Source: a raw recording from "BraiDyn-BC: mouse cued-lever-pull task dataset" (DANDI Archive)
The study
Water-restricted, head-fixed mice (25 in the archive) learned over 15 sessions to pull a lever with the right forelimb within 1 s of a tone and hold it for water. The collection was made to relate cortex-wide activity to movement and behavioural change during learning.

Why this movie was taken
It samples training day 5 in an awake female VGluT1-Cre::Ai162 mouse (VG1-GC#119, 160 days old). GCaMP6s in excitatory neurons reports population calcium, not single cells, through the intact skull. Olfactory bulbs top, visual cortex bottom, left hemisphere left. Left panel: blue-excited fluorescence, fixed contrast. Right panel: blue minus violet dF/F against each pixel's 25th percentile in this clip, -6.0% (black) to +21.2% (white); some blood-flow signal remains on vessels. Motion-corrected by the authors; no bleaching correction stated. Clip 0-59.4 s, 199 frames, about 0.3 s each (9 raw frames averaged), so faster changes are blurred. Scale not recorded. Tones (0.2 s): 3.8 and 40.5 s (successful pulls), 21.9, 36.0, 49.2 and 55.0 s (missed). Water: 4.5 and 41.2 s. Lever pulls and licks also occur outside rewarded trials; the longest pull is 41.2-45.4 s, with licking 41.2-48.2 s. Load-sensor movement is highest in the 26-28 s bin.

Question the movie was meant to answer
Does cortical activity change around tones, pulls, licking, water or other movement, and if so where and when?

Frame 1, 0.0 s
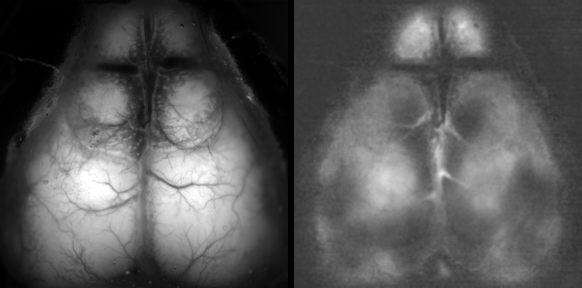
The dorsal cortex of this awake mouse is a sheet of linked areas: frontal motor cortex behind the olfactory bulbs, somatosensory cortex in the middle, retrosplenial cortex along the midline and visual cortex at the back. Its excitatory neurons carry GCaMP6s, which brightens as calcium enters during firing, so each patch reports the pooled activity of many cell bodies, dendrites and axons, smoothed by the sensor's slow decay. Because forelimb pathways cross, the right-forelimb pull should engage left sensorimotor cortex, although in other mouse tasks movement-related activity spreads across the whole dorsal cortex (PMC8324299). The experiment asks how tone, pull, lick and reward reshape this pattern early in learning.

Nearly 4 s before the first tone, the cortex is already active, and the lever and lick sensor register a brief pull and a lick at this moment. Calcium is raised in both olfactory bulbs, possibly with sniffing, and in central, probably limb-related, sensorimotor cortex on both sides, more strongly on the left. Medial frontal and much of posterior cortex sit lower. The left bias fits a right-forelimb pull, but the activity may have begun before it, with licking, posture or arousal. The bright midline sinus and its branches are probably residual blood-flow or movement signal, not neuronal firing. The raw fluorescence mostly shows where sensor and overlying vessels lie, so dF/F is the better guide to activity.

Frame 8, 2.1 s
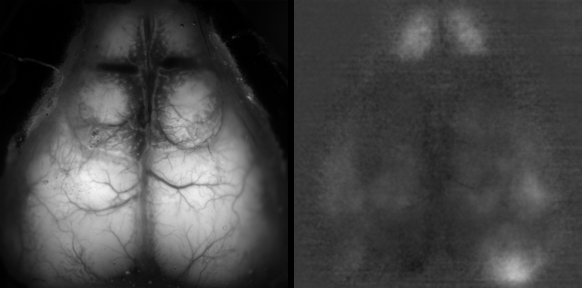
The burst of sensorimotor firing that was under way when the clip began has ended, and most of the cortex has returned near its baseline more than a second before the first tone. Calcium in the limb-related areas of both hemispheres rose a little further by 0.3 s, stayed stronger on the left, then fell to about half by 1.2 s and faded by 2.1 s. No pull or lick follows the brief ones at the start, so firing probably stopped with that movement, leaving GCaMP6s to release its calcium. The olfactory bulbs decline more slowly and stay raised, so their drive is at least partly separate.

As sensorimotor cortex quiets, the two visual areas part company. The right one, already raised at the start, sharpens into a focus by 0.9-1.2 s and climbs to about 10% by 2.1 s, while the left falls to baseline. A second right focus appears laterally at 2.1 s, possibly barrel cortex. Left-sided visual or whisker input, or spontaneous activity, could explain these; the tone cannot.

The midline vessels fade over about a second along with the burst, so they probably carry a signal tied to the movement rather than a separate event.

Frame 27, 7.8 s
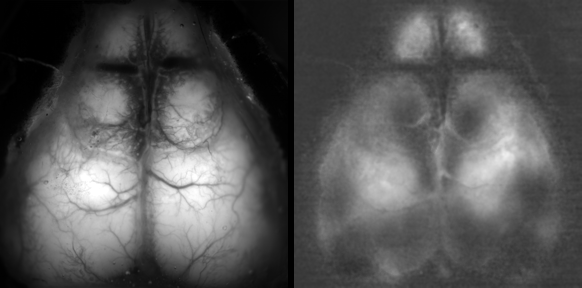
The cortex has moved from a deep lateral trough around the tone to broad, bilateral sensorimotor activity with the rewarded pull. Both probable barrel areas rise briefly at 2.4-3.0 s, then central and lateral cortex sink from 3.3 s, before the 3.8 s tone, and reach their lowest at 4.2 s. The tone therefore did not start the dip. Retrosplenial cortex brightens slightly on both sides from 3.6 s while lateral cortex sinks.

The recovery begins at 4.5 s, as pull, water and licking start together. By 4.8 s frontal-lateral motor cortex is raised on both sides while barrel areas stay low. Limb-related sensorimotor cortex strengthens through 6.0-7.8 s, past the end of the pull at 6.1 s and of licking at 7.0 s, so renewed firing is likelier than sensor decay; posture or release may drive it before the next short pull at 7.8 s. The right side is no weaker than the left, so this is not simply a right-forelimb signal. Visual areas dip at 6.9-7.2 s and recover, while the olfactory bulbs surge only by 7.8 s, possibly with sniffing.

The midline vessels brighten again with the pull; movement-related blood-volume change or slight brain motion could explain that.

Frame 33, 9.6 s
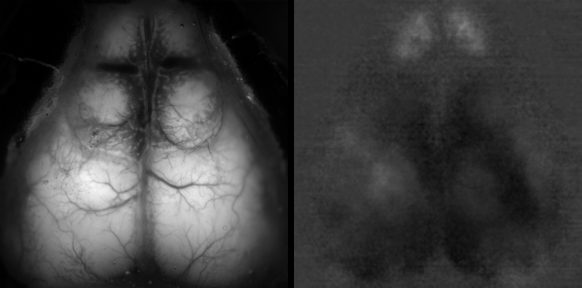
The bilateral sensorimotor burst ends, and the cortex drops into a widespread low state with no tone or water to trigger it. Limb-related areas hold their calcium through 8.1 s, ease off until 8.7 s, then fall steeply by 9.6 s. Short pulls are recorded at 7.8-8.1 and 8.6 s with a lick bout at 7.8-8.0 s, and nothing after, so the collapse follows the last pull: firing probably wanes and largely stops as the movement ends, with sensor decay setting the tail. The left limb area outlasts the right, leaving a faint remnant.

The shutdown is not uniform. A small left posterior focus, probably visual, strengthens at 8.4-8.7 s and then fades. Posterior visual and retrosplenial areas fall below baseline from 9.0 s; the right visual area is lowest at 9.3 s and partly recovers by 9.6 s, when right limb and lateral, possibly barrel, cortex are lowest. Reduced background firing is plausible, though incompletely corrected blood volume could deepen these dips. The olfactory bulbs decline but stay raised, again partly independent.

The midline vessels brighten with the 7.8-8.1 s pull and fade by 8.4 s, again tied to movement.

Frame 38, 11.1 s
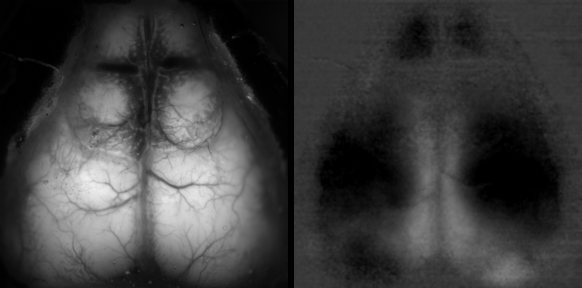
The cortex swaps one active network for another: lateral somatosensory areas shut down while retrosplenial and adjoining medial cortex switch on, with no tone or water. The last left limb activity fades by 9.9 s as a dip opens in right somatosensory cortex. By 10.5 s both lateral fields, including probable limb and barrel areas, are far below baseline, so ongoing background firing has probably fallen too, with residual blood-volume signal perhaps adding to the dip. The olfactory bulbs follow, dropping below baseline by 10.8 s, possibly as sniffing slows.

Medial cortex flickers up faintly at 10.2 s, falls back at 10.5 s, then rises sharply on both sides at 11.1 s. Vessels cross this glow as dark lines, which favours neuronal calcium over vessel signal. Visual areas dip on both sides to similar depth at 10.5 s, the left for longer, but the right rebounds into a bright focus by 11.1 s. No lick is recorded after 8.0 s and no pull between 8.6 and 11.1 s, so this is a pause between actions. In other mice limb and motor cortex also become less active in the seconds before a self-initiated lever pull (PMC9671502), so a quiet or preparatory state could explain the trough.

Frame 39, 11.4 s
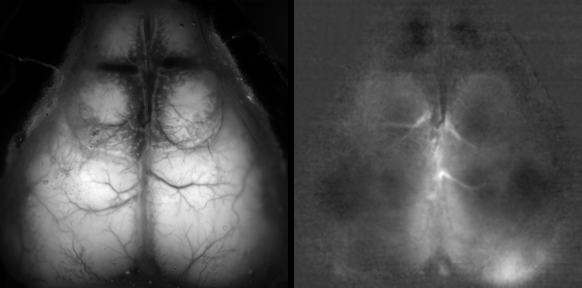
The low state of lateral somatosensory cortex breaks within 0.3 s as the mouse pulls the lever and begins to lick, unprompted by tone or water: the pull starts at 11.3 s and licking at 11.5 s. Calcium climbs steeply back toward baseline on both sides, leaving only shallow dips in the probable barrel areas, and frontal motor cortex rises slightly above baseline in both hemispheres. The recruitment is bilateral although the lever is worked by the right forelimb, so licking, posture and arousal probably share in it.

Retrosplenial cortex does not switch off in exchange. It rises further, to about 9%, as lateral cortex recovers, so at this moment the recovery is recruitment on top of medial activity rather than a swap back. The right visual focus strengthens again with no equal on the left, suggesting a separate, one-sided drive. The olfactory bulbs recover only partly and remain below baseline.

The midline sinus and its branches flip from dark to sharply bright. That is probably a movement-related blood or motion signal, and it could also add to the apparent cortical rise.

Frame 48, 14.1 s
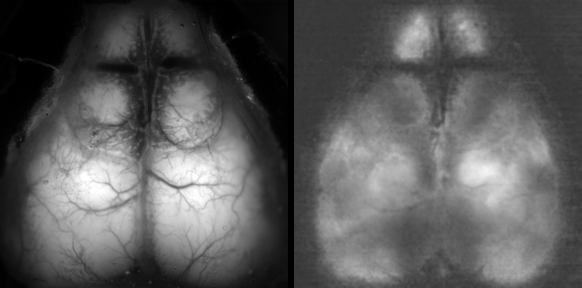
Sensorimotor cortex is held in a bilateral burst by an unrewarded pull and lick bout, followed by further short pulls, without tone or water. Frontal-lateral motor cortex and the anterior lateral, possibly mouth or face, areas are up by 11.7-12.0 s, during the pull and licking that end at 12.2 s. The left limb area leads at 12.3 s, but the right overtakes it by 12.6 s, peaks near 19% at 12.9 s and stays strong through 14.1 s as the left and frontal motor cortex weaken. Sensor decay alone would not sustain the right side this long, so its neurons probably keep firing. Short right-forelimb pulls at 13.1, 13.5-13.8 and 14.2 s continue meanwhile, so the right-sided lead cannot come from that forelimb's crossed command alone; left-limb, bracing or postural input is likely, and body movement is high at 12-14 s.

The olfactory bulbs climb from near baseline at 12.0 s to strong activity by 13.2 s, after the cortex, possibly with sniffing. The right visual focus falls to half by 12.3 s, then visual areas on both sides rise by 14.1 s, when activity also spreads through lateral cortex.

Retrosplenial cortex gives way, falling by about half by 12.0 s and lowest at 13.8 s, so its overlap with sensorimotor recovery is a brief transition.

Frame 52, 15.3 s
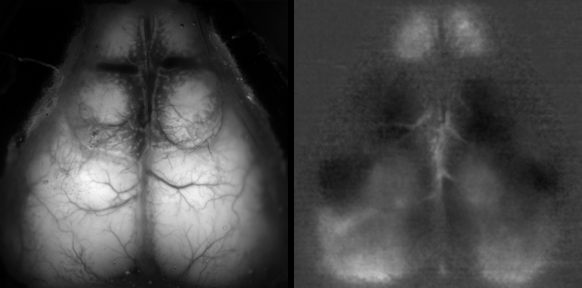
The sensorimotor burst ends with no tone or water at this moment, and activity shifts from front to back. The right limb area, which had outlasted the left, loses its lead as calcium fades from 14.4 s, and by 15.3 s both limb areas keep only a weak, nearly equal remnant. Frontal-lateral motor cortex and the probable barrel areas fall fastest, between 14.7 and 15.3 s, to well below baseline. Firing there has probably dropped under its usual background, perhaps as movement stops, though uncorrected blood-volume change after the burst could deepen the dip.

Visual cortex stays active on both sides, more strongly on the left, along with an oblique left band at its anterolateral edge, so its drive is at least partly independent of sensorimotor cortex. The olfactory bulbs stay strong until 14.7 s, then decline.

Retrosplenial cortex stays low, so its rise at 11.1 s is not an automatic partner of lateral shutdown. The midline vessels remain bright from 14.7 s, making slower blood-volume change more plausible here than brief motion.

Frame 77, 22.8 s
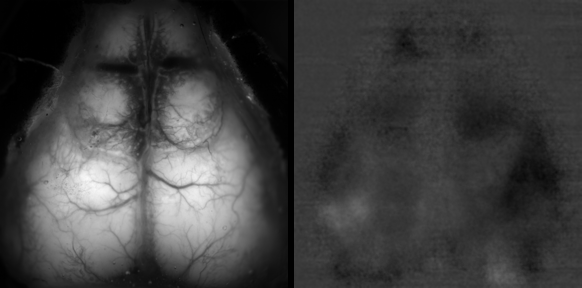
Excitatory activity goes through another cycle of lateral shutdown and movement-linked recovery, then meets the missed tone without a sustained sensorimotor burst. By 16.5 s, probable limb and barrel areas fall far below baseline on both sides with only a weak, brief retrosplenial rise, so the two are not strictly opposed. At 17.1 s frontal motor cortex and small lateral foci flash on both sides for a single frame, with limb areas still deeply low, just before a pull and licks at 17.5-18.1 s; this could be preparation or an unmeasured movement. With the pull, frontal cortex rises again and limb areas on both sides reach about 8-9% by 18.3 s. The bulbs, still low at 17.4 s, surge by 18.9-19.2 s as frontal and barrel cortex sink, possibly with sniffing.

The right visual focus strengthens from 19.5 s and peaks around 20.4-21.6 s, largely independent of sensorimotor cortex. Barrel, medial frontal and bulb activity is raised at 21.6 s, just before the 21.9 s tone, so the tone probably did not start it. By 22.8 s this has largely collapsed, leaving weak left posterolateral and right visual foci. Unlike the rewarded trial, no broad motor activity is evident 0.9 s after the tone, though a brief response could be missed.

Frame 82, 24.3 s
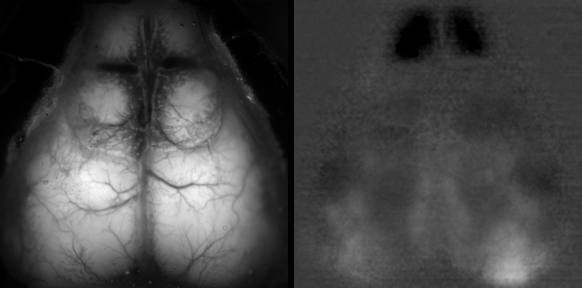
Posterior and medial cortex take over while frontal motor cortex stays quiet, so the missed tone still draws no sustained motor burst 2.4 s later. Right barrel cortex is lowest at 23.1 s, then climbs back toward baseline. Retrosplenial cortex switches on abruptly on both sides at 23.7 s, holds through 24.0 s and is fading by 24.3 s. Because this rise starts during lateral recovery, it is not a simple mirror of lateral shutdown. It also comes 1.8 s after the tone, late for a direct auditory response, and spontaneous quiet-state activity is likelier.

Left posterolateral activity spreads back into probable visual cortex by 23.4-24.0 s. The right visual focus nearly vanishes at 23.1 s, returns at 23.4 s and becomes the strongest site by 24.3 s, so it is partly independent of the retrosplenial event. The olfactory bulbs fall far below baseline, possibly as sniffing slows. Low bulbs with retrosplenial and right visual activity resemble 11.1 s, hinting at a recurring state.

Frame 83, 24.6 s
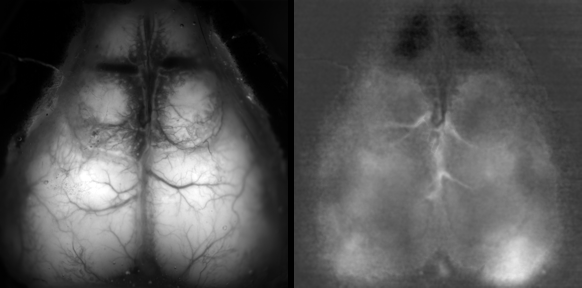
Much of the dorsal cortex lifts together within 0.3 s, ending the quiet posterior-medial state as the mouse pulls and licks too late for the missed tone. Both begin at 24.6 s, 2.7 s after it, so the rise is tied to movement rather than to a direct tone response; arousal may contribute. Calcium rises on both sides in probable limb-related sensorimotor cortex and along the front and outer edge of frontal motor cortex, while central frontal cortex gains less. The right limb area gains as much as the left, so this is again not just a right-forelimb command.

The right visual focus stays strongest, near 16%, and the left visual area also brightens, so posterior drive continues under the new recruitment. Retrosplenial cortex no longer stands out, because it rises only slightly while neighbouring cortex catches up. The olfactory bulbs recover partly but remain below baseline.

This closely repeats 11.1-11.4 s, which also came with a pull and licking, strengthening the idea of a recurring transition into action. The midline vessels again brighten abruptly, so slight brain motion or incompletely corrected blood signal could inflate the broad rise.

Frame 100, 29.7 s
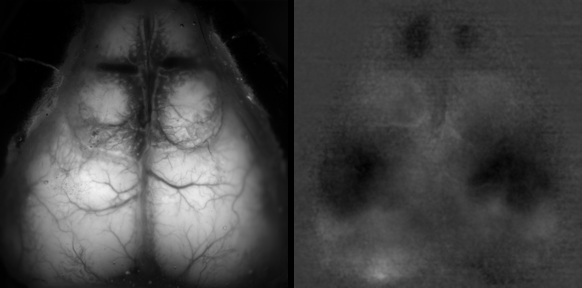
The transition at 24.6 s grows into a sustained bilateral burst carried by a run of pulls, then collapses after the last of them. Pulls are recorded at 24.6-25.0, 25.6-25.9, 26.7-27.2 and 27.6-28.3 s. By 25.5 s the limb areas are strongly active, the left slightly more, with frontal-lateral motor and visual cortex. The midline vessel flash has faded while the cortical rise has grown, so the recruitment was not merely brain motion. Frontal motor activity falls by 26.4 s as the olfactory bulbs surge, again lagging the cortex. The limb areas hold until 28.5 s, spanning the 26-28 s peak in load-sensor movement; their near symmetry suggests whole-body effort and sensory feedback around the right-forelimb pulls.

Retrosplenial cortex stays moderately raised, at about 3-7%, below its neighbours, so it takes part in this burst rather than opposing it. Activity shifts into oblique bands between limb and visual cortex, possibly parietal or higher visual areas, clearest on the left at 27.0 s and the right at 28.8 s. By 29.7 s lateral somatosensory cortex and the bulbs are below baseline. Sensor decay cannot explain that undershoot; reduced background firing, perhaps with blood-volume change, probably does. A left posterior, probably visual, focus remains, while the right one has gone.

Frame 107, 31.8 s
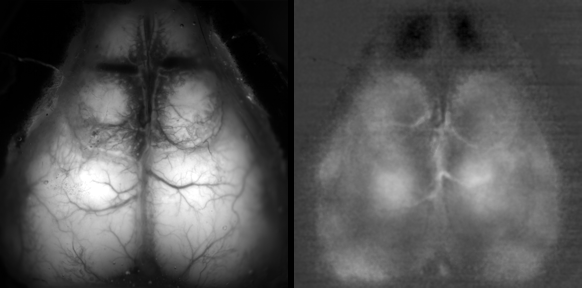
Sensorimotor cortex climbs out of its trough and enters another bilateral burst with a spontaneous pull, over 4 s before the next tone. Lateral somatosensory cortex is lowest at 30.0 s, then recovers unevenly. The right posterolateral part returns first, leaving an oblique low strip by 30.6 s, while the left side lags. Frontal motor cortex rises on both sides at 30.3-30.6 s but fades by 31.2 s, with no pull or lick recorded, so this early activity does not run straight into the burst.

A pull begins at 31.5 s and licking at 31.6 s. In that first frame right posterolateral and visual cortex brighten abruptly and medial, possibly hindlimb, sensorimotor areas begin to rise; by 31.8 s the visual focus has weakened and the medial areas have ignited on both sides, to about 12%, amid a broad rise. The midline vessels brighten too, so motion or blood signal may inflate the broad rise, but hardly explains the discrete limb foci.

The olfactory bulbs stay far below baseline, again lagging cortex. Retrosplenial cortex rises only in the same frame as the pull, so a retrosplenial lead like that at 11.1 and 23.7 s is not required for the transition.

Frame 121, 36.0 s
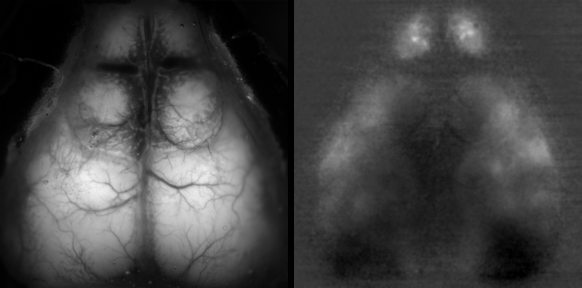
The sensorimotor burst spreads from the limb areas into lateral motor and face-related cortex, then winds down before the 36.0 s tone. Medial limb foci are strongest on the left at 32.1 s and stay strong at 32.4 s as the midline vessel flash fades, so they were not merely motion. The pull and licking end at 32.4 s, yet frontal-lateral motor and lateral, probably mouth or whisker, areas then double to about 17-19% on both sides at 33.0 s, and the bulbs surge from below baseline. Faint edges outside the brain also suggest slight movement. This second phase therefore needs another source: orofacial or body movement that the lever and lick sensor do not register, such as chewing, grooming or whisking, is likely.

Visual cortex, bright at 32.4 s, does the opposite: the right side falls below baseline from 33.3 s and the left is clearly low by 36.0 s. Reduced firing or blood-volume change could explain this.

The left limb area fades before the right, while lateral motor and face areas last longest. Medial cortex, including retrosplenial, sinks to or below baseline as the bulbs stay high. This decline precedes the tone, so the tone arrives on a waning network and did not cause it.

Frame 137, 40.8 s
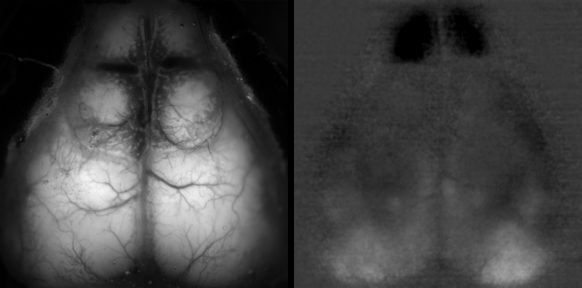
The cortex shifts from orofacial-motor to visual dominance, and the missed tone at 36.0 s does not rekindle the motor burst. Lateral motor and face areas keep fading through 36.9-37.5 s, the right lateral focus lasting longest. Visual cortex climbs from its deep trough through 38.4 s to about 10% on both sides at 39.0 s, joined by posterolateral, possibly barrel, areas. No pull or lick is recorded and body movement is at its lowest. This rise peaks 3 s after the tone, so visual or whisker input or a spontaneous state change is likelier than an auditory response.

A weak frontolateral rise at 39.0 s, shared by most of the cortex, fades within about 0.6 s and does not grow into a burst. By 39.9 s right lateral somatosensory cortex is below baseline and right visual cortex has nearly gone quiet, while the left persists. The bulbs fall far below baseline, recover partly, then sink again.

Both visual areas were already recovering at 40.2 s, before the successful tone at 40.5 s, and by 40.8 s are active again, the right more strongly; retrosplenial cortex is faintly raised, but limb and frontal motor areas remain quiet. No strong motor build-up precedes this trial's pull, echoing the low lateral state at the first rewarded tone, though two trials prove little.

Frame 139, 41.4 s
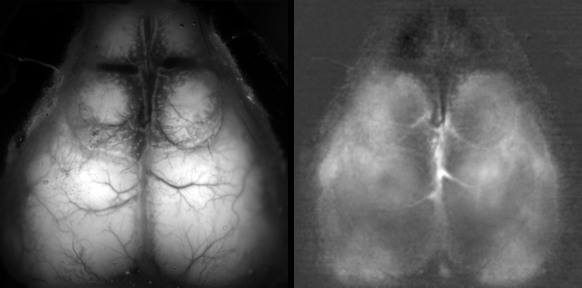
The rewarded trial abruptly recruits the sensorimotor network on both sides about 0.6 s after the tone, close to the start of the pull and water delivery at 41.2 s. Frontal motor and lateral somatosensory cortex lift from quiet at 41.1 s. By 41.4 s the rise is strongest in left frontal-lateral motor cortex, the lateral, probably face or whisker, areas and a right limb-related focus. The slight left frontal bias fits a right-forelimb command, but the left limb area keeps a dim centre while the right one brightens, so posture, licking or arousal probably contribute. Averaging over 0.3 s cannot separate tone, movement and reward.

Visual cortex stays active but no longer dominates, and its right side weakens. The olfactory bulbs rise from far below baseline without reaching it, again lagging cortex. Retrosplenial cortex does not clearly lead. The bright midline vessels and a faint line outside the brain suggest motion, which may inflate the broad rise but hardly explains its growth in discrete areas.

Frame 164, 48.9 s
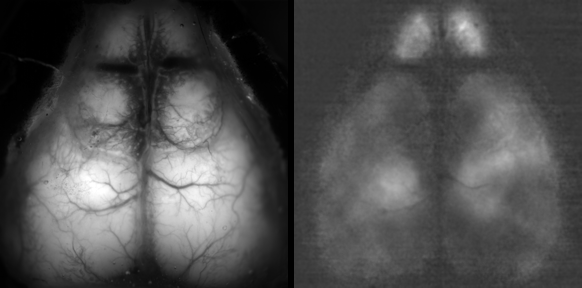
The rewarded pull grows into the longest bilateral sensorimotor episode so far, about 8 s, lasting through the pull and then most of the licking, so repeated or continued firing is far likelier than slow sensor decay. Both limb areas, frontal-lateral motor cortex and the lateral, probably face or mouth, areas peak about 0.5 s into the pull, at 41.7 s, with left frontal motor above right but the right limb area above the left. The left limb area leads from 43.2 s, which fits holding with the right forelimb, but the lead is not steady.

All of these weaken by 45.0 s, yet the limb areas strengthen again to 46.5 s, after the hold ends at 45.4 s. A second brief pull at 45.8 s coincides with a jump on the right, so renewed limb movement, release, posture or the ongoing licking could drive this; the long hold cannot. The lateral areas recover only partly and then fade while licking continues, so they do not simply track it.

Visual cortex again moves oppositely, deepest at 45.0 s and most so on the right; it recovers by 47.1-47.4 s, but the right side sinks as low again by 48.3 s. The bulbs stay weak until a late surge by 47.4 s, possibly as sniffing resumes. By 48.9 s, after licking stops, the limb areas are fading, before the next tone.

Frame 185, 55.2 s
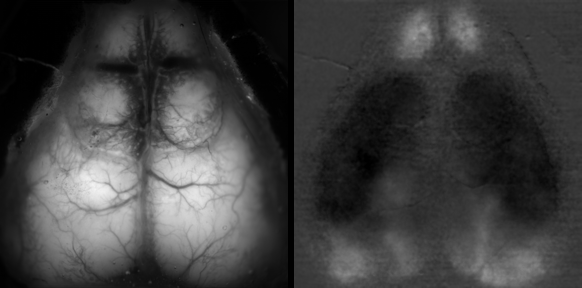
The missed tone at 49.2 s arrives as sensorimotor cortex is shutting down and does not rescue it: by 49.8 s, when the rewarded trial at 40.5 s was already igniting, both limb areas are nearly quiet. The right visual focus switches on and strengthens to about 10% by 51.0 s, with probable barrel foci, the right stronger, while anterior lateral cortex sinks.

A late pull at 51.3-51.5 s, with licking until 52.7 s, then brings a bilateral burst in frontal-lateral motor, face and limb areas, climbing from 51.3-51.6 s and peaking in frontal motor cortex at 52.2 s. Coming 2.1 s after the tone but together with the pull, it fits movement rather than a delayed auditory response. The midline vessel flash has faded by 53.1 s while limb activity on both sides is still strong, so motion cannot explain it. The bulbs again surge after the cortex.

By 54.0 s activity evens out and reaches visual and retrosplenial cortex. By 55.2 s frontal and lateral cortex are far below baseline, while visual areas and the bulbs stay active. The tone came only 0.2 s earlier and the fall was under way by 54.3 s, so this collapse began before it; reduced firing plus blood-volume change could explain its depth.

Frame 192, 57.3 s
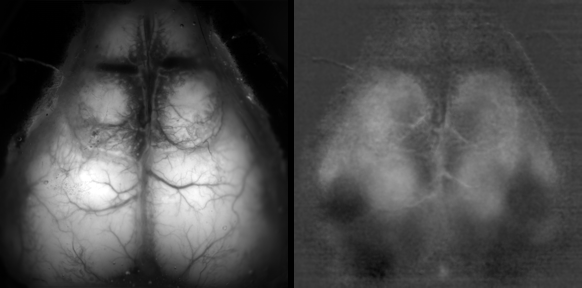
The missed tone at 55.0 s meets a cortex still shutting down, and sensorimotor activity returns only with a late pull and licking at 56.8-57.5 s. Lateral somatosensory cortex sinks further through 55.8 s as the bulbs and visual foci fade. Retrosplenial and adjoining medial cortex are active on both sides at 56.1-56.4 s, as at 11.1 and 23.7 s, but fade by 56.7 s while lateral cortex stays deeply low. Medial activity therefore neither mirrors lateral shutdown nor must overlap recovery, though it may mark a quiet or preparatory state; in other mice sensorimotor activity also dips before self-initiated lever pulls (PMC9671502).

As the pull begins, a bilateral rise starts within 0.3 s, and by 57.3 s limb and frontal-lateral motor areas strengthen, the left side most. The left bias fits a right-forelimb pull, though licking and posture recruit the right as well. Probable barrel and left visual areas remain low, so recruitment is selective. The vessel flash suggests motion or blood signal, but hardly explains these growing foci. After missed tones, bursts have come only with late pulls about 2-3 s on, or not at all, which argues against a fixed auditory response. The bulbs again lag, still near baseline.

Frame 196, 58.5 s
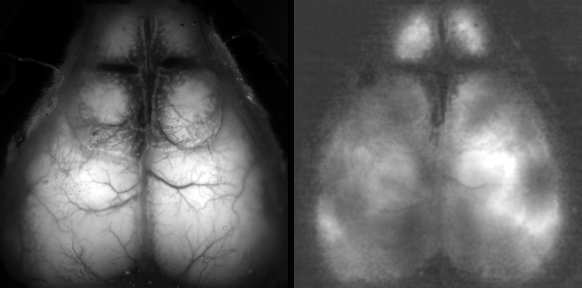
The burst becomes lopsided, as the right hemisphere keeps building while the left levels off. Both limb areas strengthen until 57.9-58.2 s. The right then climbs steeply by 58.5 s, its brightest part reaching the top of the dF/F range, while the left limb area stays near 10% and left frontal-lateral motor cortex fades. A rise this large needs renewed firing, not sensor decay. The vessel flash has faded by 57.6 s, so motion is not the source. The longer pull and licking ended at 57.5 s and only brief lever contact is recorded near 58.7 s, while body movement in this period is the second highest of the clip. Crossed limb pathways therefore suggest left-limb or postural movement more than the right-forelimb pull.

From 58.2 s, right activity extends in a band toward posterolateral cortex, curving around a probable barrel patch that gains much less, so neighbouring areas are recruited unequally. A weaker left posterolateral focus also rises. These may lie near auditory cortex, but 3 s after the missed tone they are unlikely to be a direct response to it. Visual areas recover from their trough. The bulbs surge from 57.6 to 58.2 s, again after cortex, possibly with sniffing.

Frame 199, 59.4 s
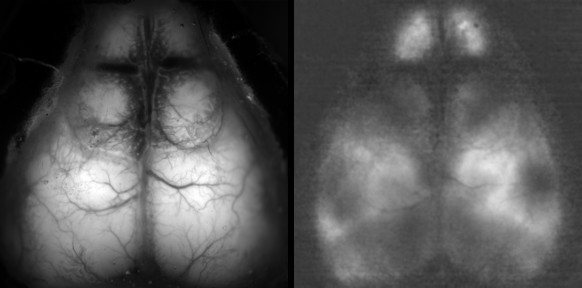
The lopsided burst passes its peak and becomes more even, as the right limb area declines while the left holds steady. Right limb activity peaks at 58.8 s and, with its posterolateral band, falls by 59.4 s, fitting reduced firing with slow GCaMP6s decay. The left limb area keeps about 10% throughout, so its neurons probably continue firing rather than rekindle. The midline vessel flash at 58.8 s comes with the brief pull at 58.7 s, and another is recorded at 59.3 s; limb activity outlasts the flash, so it is not merely motion.

Frontal motor cortex fades on both sides while limb areas stay active, so sensory feedback may now contribute more than motor command. Probable barrel patches stay well below the surrounding bands, visual areas ease slightly and the bulbs remain high, within the high body movement of the last 2 s.

The clip thus ends on a burst without reward. Cortical activity here follows recorded pulls and licks, and probably other body movement, more consistently than tones, though one recording cannot establish cause.

